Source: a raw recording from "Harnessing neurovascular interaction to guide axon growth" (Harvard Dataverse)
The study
The authors grow microvessels from human brain endothelial cells (hCMEC/D3) and GFP-labelled human brain pericytes in collagen/hyaluronan gels inside microfluidic devices, with or without interstitial flow, and test their barrier function. No neurons or axons are described in this assay.

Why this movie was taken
It is one of several stage positions recorded in a barrier assay, with and without thrombin; fields from one device may overlap, and not every field need contain a lumen. Here the file name gives a low-hyaluronan gel, static culture, day 5, perfusion at 1 µL/min with 10 U/mL thrombin, the assay's negative control. 4-kDa FITC-dextran is perfused through the gel, outside the vessels (cells and dye are inferred from the paper). Grey is 488 nm fluorescence: GFP pericytes and diffuse dextran share this channel, endothelial cells are unlabelled, and dye-excluding cells or lumens look dark. Single confocal plane, 0.82 µm/pixel, 61 frames 60 s apart (0 to 60 min). Time 0 is frame 1; perfusion onset is unrecorded. Contrast is fixed (gamma 0.7), the detector can saturate, and the movie is not registered, so gel or focus drift can move cells or take them out of the plane.

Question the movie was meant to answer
Where and when does dextran signal appear in the field, and does it enter any vessel lumen or cell-shaped dark region during perfusion with thrombin?

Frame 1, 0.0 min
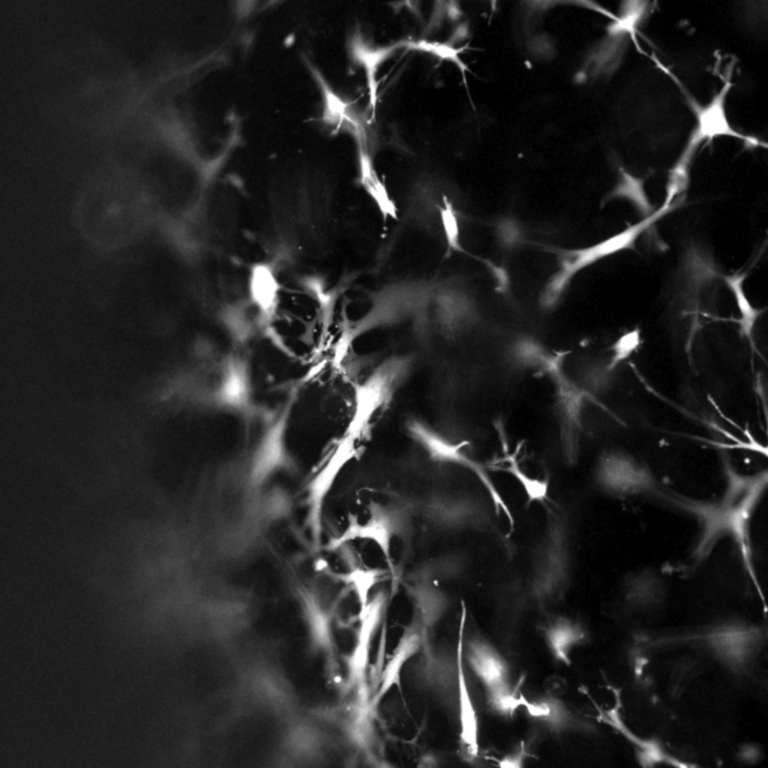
Brain pericytes populate a soft collagen/hyaluronan gel, spread as branched, star-shaped or spindle cells whose thin processes reach through the matrix and toward one another. Their GFP marks cell bodies and processes; many are blurred because they lie above or below the focal plane. Unlabelled brain endothelial cells share the gel and, where they have assembled, should form tubes that pericytes wrap and stabilise.

In a working barrier, tight and adherens junctions keep even a small 4-kDa dextran from passing between endothelial cells. Thrombin, through PAR-1 and RhoA-driven contraction, is known to pull those junctions open. Here dextran arrives from outside the vessels, so a leak would appear as signal filling a dark, enclosed lumen.

At this first time point, the gel between pericytes is nearly black, so little dextran has reached it. A faint, even haze lies beyond the dense pericyte border, probably the medium channel at the gel's edge and perhaps early tracer, though medium background could look the same. Pericytes crowd along that border, some in sheets and webs framing small dark gaps. Those gaps could be spaces between processes, endothelial cells or lumens; one plane cannot tell, and no vessel is certain. The pericytes remain well spread, with no obvious general rounding.

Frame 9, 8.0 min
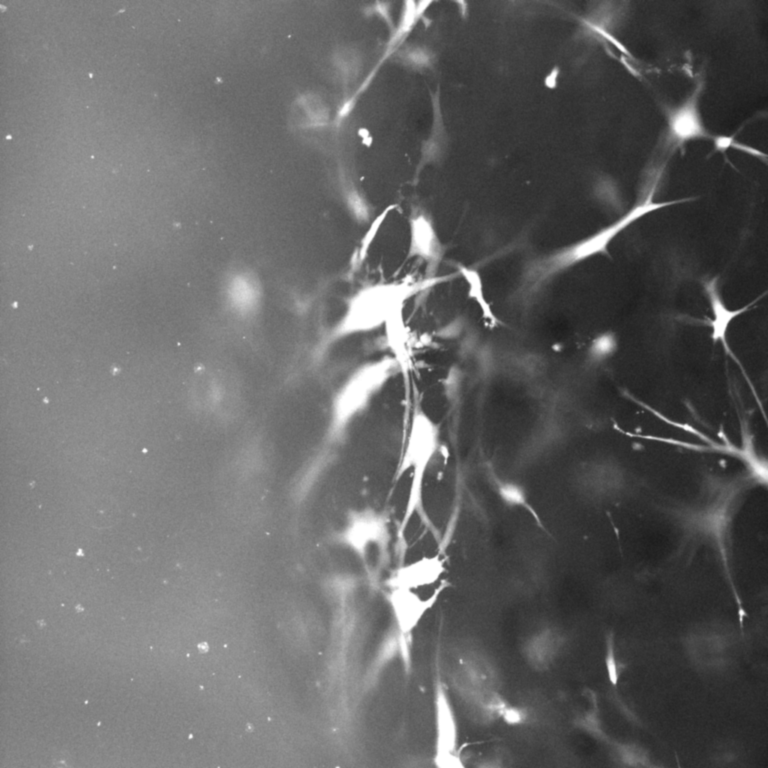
Dextran has arrived, entering from the open side beyond the pericyte border. That side brightens steadily from the first minute, roughly doubling between 0 and 1 min. Small bright particles there, perhaps debris or dye aggregates, change place completely from one minute to the next, so it is open liquid, supporting the earlier reading of the medium channel. The gel between pericytes follows within 2–3 min but more weakly, grading from grey at the border to darker deep in the matrix. A 4-kDa tracer can diffuse a few hundred micrometres in water-filled gel in minutes, so diffusion could explain this, perhaps with some flow.

Border pericytes seem to change shape, but cells fade while others sharpen across the field, and deeper cells shift together by nearly 20 µm toward the channel. The plane is probably drifting through the gel, so this is not evidence of thrombin-driven contraction; deeper pericytes keep their branches.

A small pocket framed by pericyte processes stays darker than the gel beside it. It could be an unlabelled endothelial cell or a lumen, but it came into view with the drift, so neither exclusion nor leak can be judged yet.

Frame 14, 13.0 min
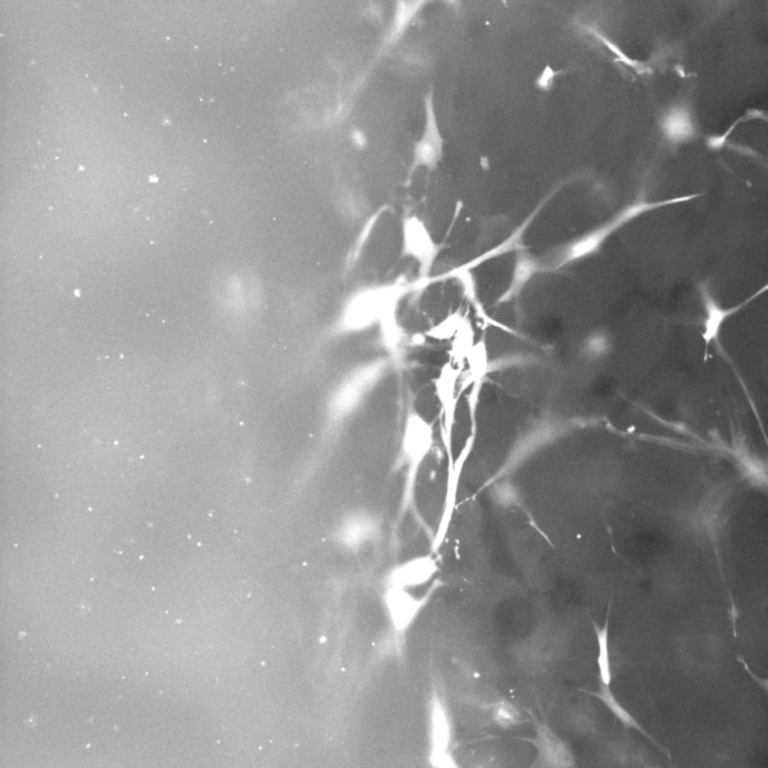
Dextran keeps spreading into the gel. The medium side and the matrix between pericytes both brighten steadily each minute, and even the deepest gel is now clearly grey. The gradient still falls from the border inward, as expected if tracer is moving in from the channel by diffusion, perhaps helped by flow.

The rising dye now reveals what it has not entered. Small rounded spots and faint dark streaks stand out in the gel beyond the border, some barely visible earlier. These are probably unlabelled endothelial cells or other cell bodies with intact membranes excluding dextran; no continuous wall or tube identifies a lumen. The pocket noted earlier has become greyer and less distinct, but out-of-focus light and drift prevent calling this leak.

The dense pericyte web at the border, and a long process reaching it from deeper gel, sharpen gradually from blurred shapes already present, while neighbours fade. That fits continuing focal drift rather than outgrowth or thrombin-driven contraction; the pericytes still in focus stay spread.

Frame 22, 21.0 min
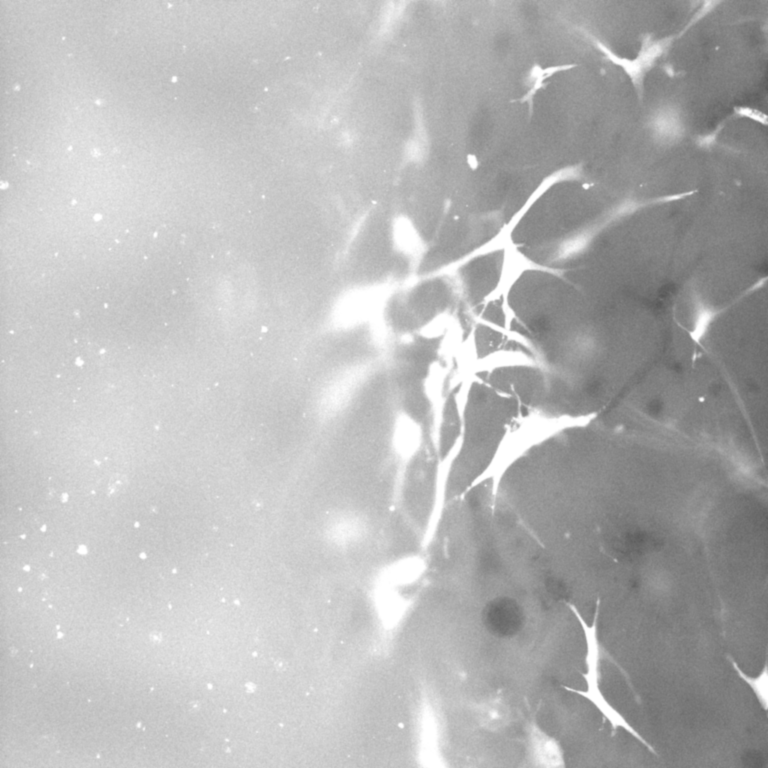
Dextran keeps loading the matrix. The deep gel has brightened steadily and is now mid-grey, still dimmer than the medium side, so tracer is probably still moving inward.

Against this brighter gel, two kinds of structure stand out by excluding dye. A round body in the deeper gel, a faint smudge at 13 min, becomes a crisp dark disc. It could be a rounded unlabelled cell, a small cyst or a lumen cut across. A thin dark strand, visible from about 16 min, runs from the tip of a spread pericyte to dark spots deeper in. It is probably an unlabelled endothelial process or narrow sprout meeting the pericyte, though one plane cannot show whether it is hollow. Both stay darker than their surroundings, so neither shows clear dextran entry despite the thrombin.

The branched pericytes here sharpen from blurred shapes already in place while border cells fade, as expected from continuing focal drift. They remain spread, without visible contraction.

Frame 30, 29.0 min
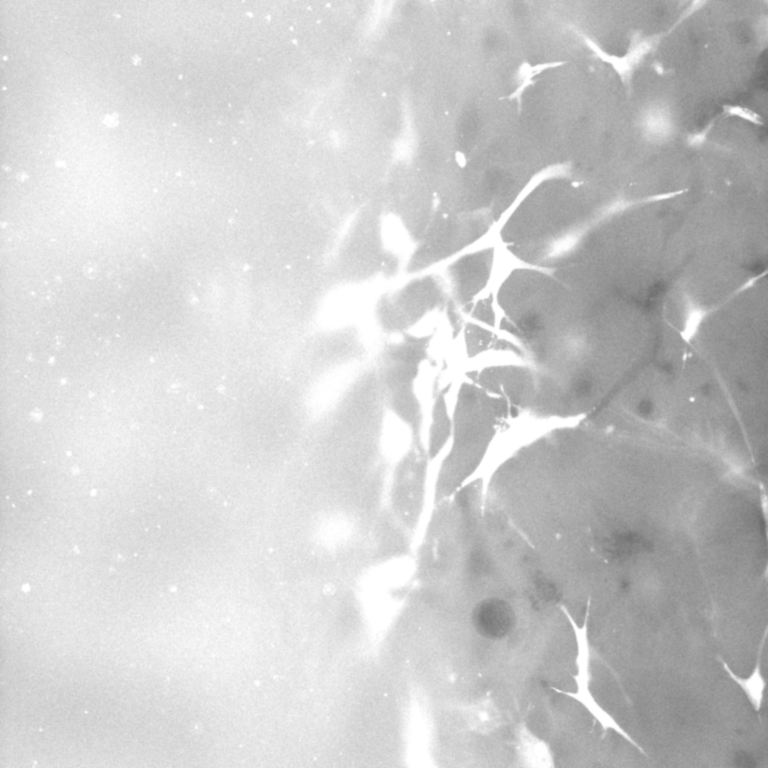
Dextran keeps loading the matrix. The gel and the medium side both brighten gradually and the deep gel stays dimmer, so the tracer has not yet evened out across the field.

The brighter background shows that the dark strand at the pericyte tip belongs to a longer structure. It runs to a dark, irregular node, from which fainter branches continue deeper. This branched continuity favours unlabelled endothelial cells joined by processes or a narrow sprout, though other unlabelled processes remain possible and no lumen is resolved. The strand, the node and the round body all remain darker than the gel beside them. The round body lightens slightly as the gel does, which out-of-focus dye above and below could explain, so this is not evidence of leak.

Pericytes keep their branches and mostly their focus, so focal drift seems to have slowed. Cells move together about 7–8 µm toward the channel, probably gel or stage drift rather than migration or thrombin-driven contraction.

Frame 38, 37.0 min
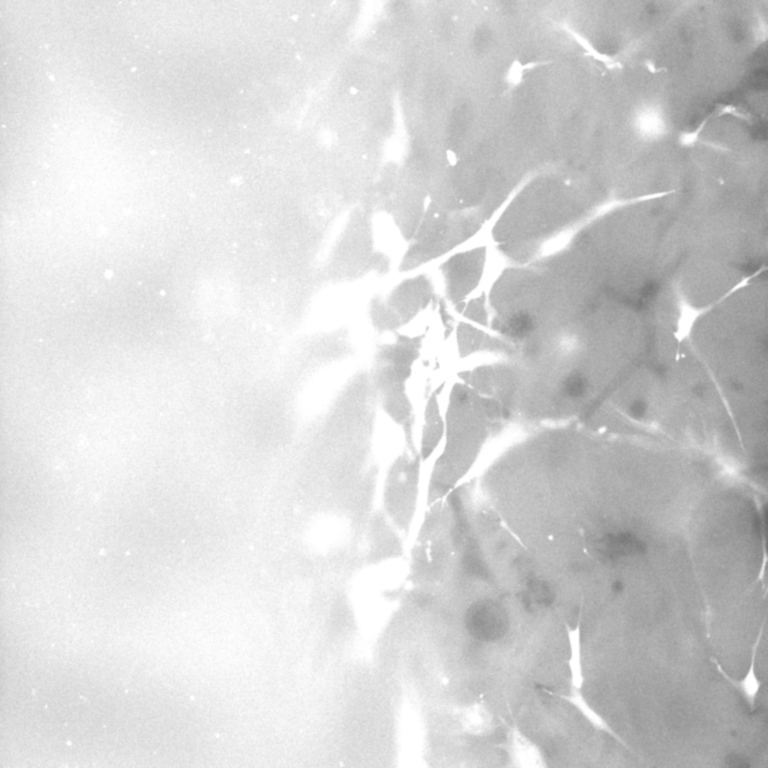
Dextran is still loading the matrix, but gently. The deep gel gains a little brightness and stays dimmer than the medium side, which is now close to the display's upper limit, so a plateau there could not be read as equilibrium.

The dark strand and its branched node still stand out against the brighter gel, so neither shows clear dye entry under thrombin. The round body loses contrast and its edge softens, which alone might suggest leak. However, it is only as faint as it was at 13 min, before it came into focus, although the gel around it is now about twice as bright. Small dark spots among nearby pericytes also become clearer, favouring a change of plane over dextran crossing a membrane. At the deep edge, a broad dye-excluding band has drifted into view; it could be a column of unlabelled cells or a vessel, but no wall is resolved.

The pericytes agree: the spread cell touching the strand blurs, while the long fine processes beyond its tip and a neighbouring spindle cell sharpen. Those processes were sharp in the first minutes, so the focal plane has turned back toward its earlier depth. Cells shift together roughly 5 µm toward the channel. Arms that seem to shorten are probably leaving focus, so thrombin-driven contraction is not shown.

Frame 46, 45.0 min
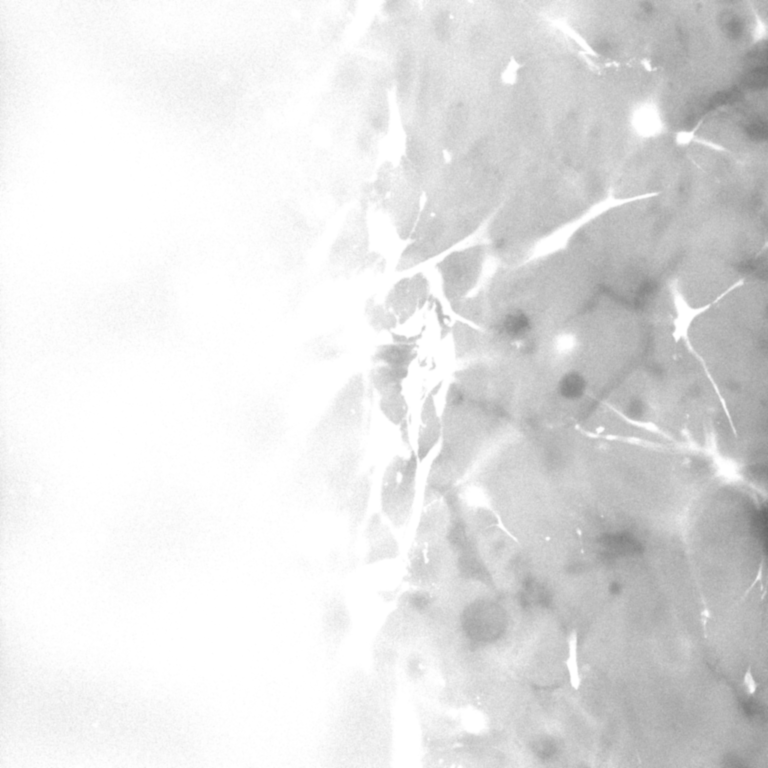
Dextran loading picks up again. The deep gel brightens more than over the previous interval, and from about 41 min the medium side climbs until much of it saturates, so the real difference between channel and gel can no longer be read. Two other fields with the same gel and thrombin dose brighten faster at the same time, one of them overlapping this one. More tracer arriving is therefore likelier than local focal drift, though a change in illumination would look the same.

Dye exclusion persists despite thrombin. A small round body among the pericytes sharpens into a crisp dark disc, probably an unlabelled cell, and the larger round body, strand, node and deep-edge band stay darker than the gel. A second faint dark strand emerges from about 42 min, running from the border web toward the first; it could be another endothelial process, but no lumen is resolved.

The spread pericyte fades while the first strand persists, so they may lie at different depths; the contact I suggested earlier could be mere overlap. Neighbouring pericytes sharpen while sideways movement slows to about 2 µm, again favouring a change of focal depth over contraction.

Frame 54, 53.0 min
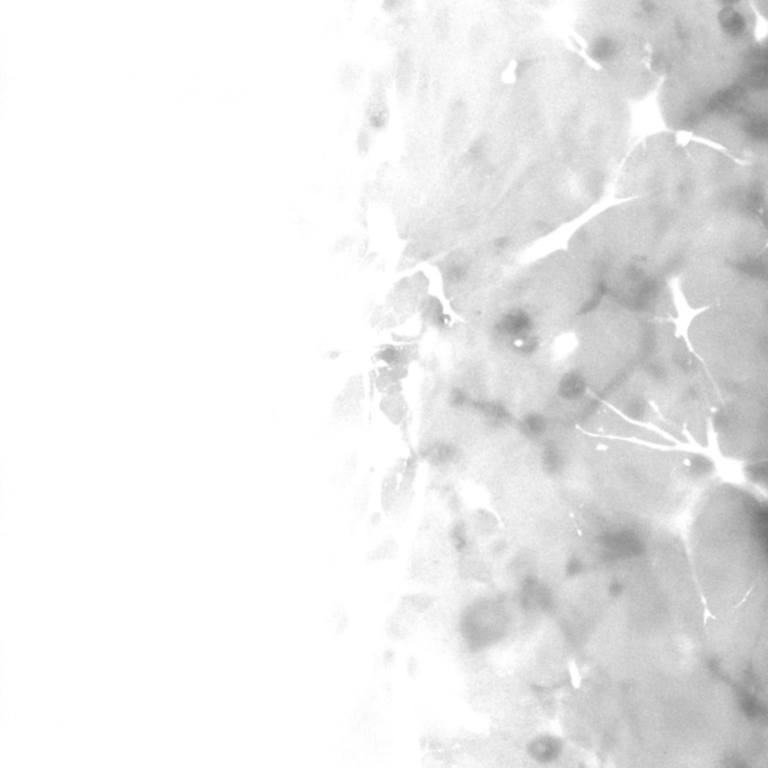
Dextran keeps accumulating throughout the gel. Brightness just inside the pericyte border climbs towards saturation and swallows many border pericytes, and the deepest gel also gains, by about three-quarters as much, so the inward gradient persists. The channel side is fully saturated and can no longer report concentration.

Thrombin still has not visibly opened the dye-excluding structures. From about 48 min the second strand resolves into a chain of rounded dark swellings joined by thin links, strengthening the reading of unlabelled, probably endothelial, cells connected end to end, though no hollow core shows. A rounded body well inside the gel, about 30 µm wide, gains a dark rim and a small paler spot as it sharpens; that could be cell structure or a small cavity, not proof of dye entry.

A pericyte arches around a large, smooth oval region deeper in, a possible vessel outline. Its interior has brightened in step with the gel beside it, at about nine-tenths of that level since 21 min, so it is probably matrix framed by the pericyte rather than a sealed lumen.

Another pericyte turns from a blurred blob into an angular, branched cell, the same form it had in the first minutes, while the border web fades. Sideways movement has nearly stopped, so this fits the focal plane returning to an earlier depth, not contraction.

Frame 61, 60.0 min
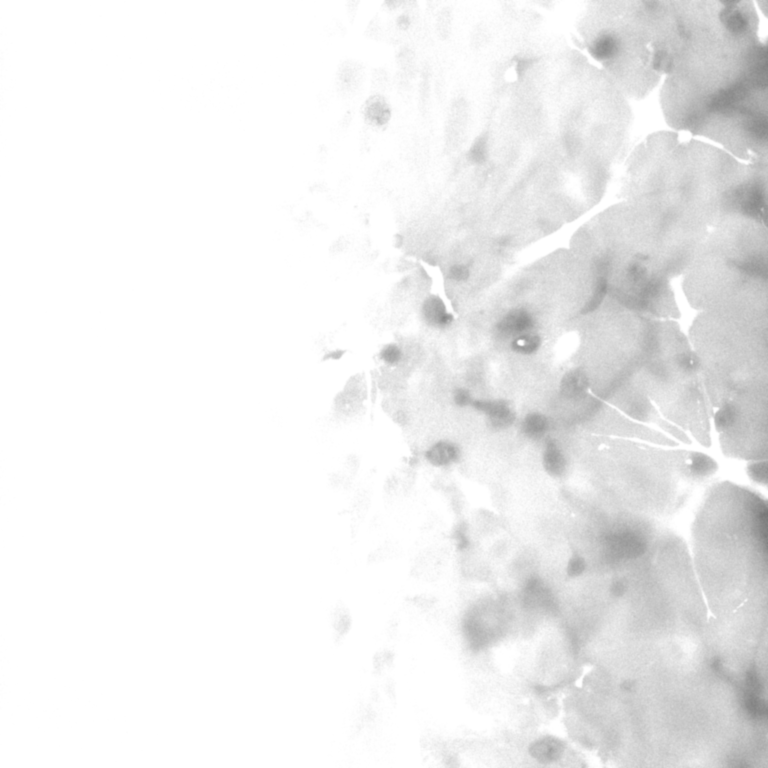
Dextran continues to load the gel gently up to the end. Matrix near the border is close to saturation, and the deepest gel gains at least as much as the border, so the inward gradient is shrinking. It still persists at 60 min, with the deepest gel at about three-quarters of the border level.

Rounded bodies along the border and around the branched pericyte emerge gradually as discrete dye-excluding shapes, several with mottled interiors. That texture suits whole cells with internal structure better than empty lumens. The chain of swellings sharpens too, and a neighbouring swelling beside it becomes distinct, but no hollow core appears. The ringed body loses its clear rim and pale spot, weakening my cavity suggestion. The band at the deep edge, about 20 µm wide, stays clearly darker than the gel, so it shows no filling.

One round body at a pericyte's process tip lightens while neighbours darken; focal drift explains this, though dye entry cannot be excluded. The large oval keeps step with the gel.

Some pericyte processes look shorter as others sharpen, but several deep cells, back near their early focal depth, keep the branched outlines of the first minutes, so broad contraction is not seen. Dextran clearly permeated the matrix, but this field identifies no lumen and cannot test thrombin's effect on the barrier.

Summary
Brain pericytes, marked by GFP, live spread and branched in a collagen/hyaluronan gel and form a dense web along its edge. Unlabelled, probably endothelial, cells share the gel and appear only as tracer fills the matrix around them. At 0 min the gel is nearly black. From the first minute dextran brightens the adjoining medium side, and within 2–3 min it begins entering the matrix, probably by diffusion with some possible flow. The deep gel is clearly grey by 13 min and mid-grey by 21 min; its gain slows by 37 min and picks up again by 45 min, while the medium side saturates. The inward gradient shrinks but persists to 60 min.

The loaded matrix exposes dye-excluding structures: a round body about 33 µm wide (21 min), a branched strand (29 min), a band at the deep edge (37–60 min), and a chain of swellings with many mottled round bodies (53–60 min). The focal plane drifts away until about 21–25 min and then returns, so cells leave and re-enter focus. Several deep pericytes reappear at 53–60 min with the branched outlines of the first minutes, so the movie shows no clear thrombin-driven pericyte contraction.

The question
The movie answers this partly. It clearly shows where and when dextran appears: medium side first, from the first minute, then the border gel and deeper matrix (3, 13, 29, 45 and 60 min). Saturation hides later channel levels, and focal drift weakens local comparisons.

Entry into a lumen is not answered, because no lumen is identified. The large oval beside a pericyte brightens in step with the gel next to it, so it is probably matrix rather than a sealed vessel. The band at the deep edge, about 20 µm wide, is the most vessel-like dark shape, but it leaves the field, shows no wall and does not fill. Most dark bodies and strands stay darker than the gel (29–60 min), so no clear entry is seen. The large round body lightens relative to the gel only as it blurs, returning to the contrast it had at 8–13 min. With no confirmed vessel and no matched untreated comparison, thrombin's effect cannot be judged.

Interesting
First, swellings joined by thin links form a chain (53–60 min), and a separate branched strand links dark nodes (29–45 min). These could be endothelial cells connecting before a tube hollows out. I am moderately confident that cells are joined, but not of their identity. CD31 or VE-cadherin staining with z-stacks would test identity and any hollow core.

Second, several dye-excluding round bodies lie against pericyte process tips or branch points at 60 min. Pericytes may hold or recruit endothelial cells, but overlap in depth is possible, so confidence is low. Two-colour 3D imaging, comparing contacts with randomised positions, would test this.

Third, pericytes crowd at the gel edge and are sparser deeper in (0–29 min). They may favour nutrients, oxygen or stiffness there, or the edge may simply have been seeded more densely. The crowding is clear in these planes, but its cause is a guess. Tracking from seeding to day 5, with oxygen or medium supply altered, would separate these.

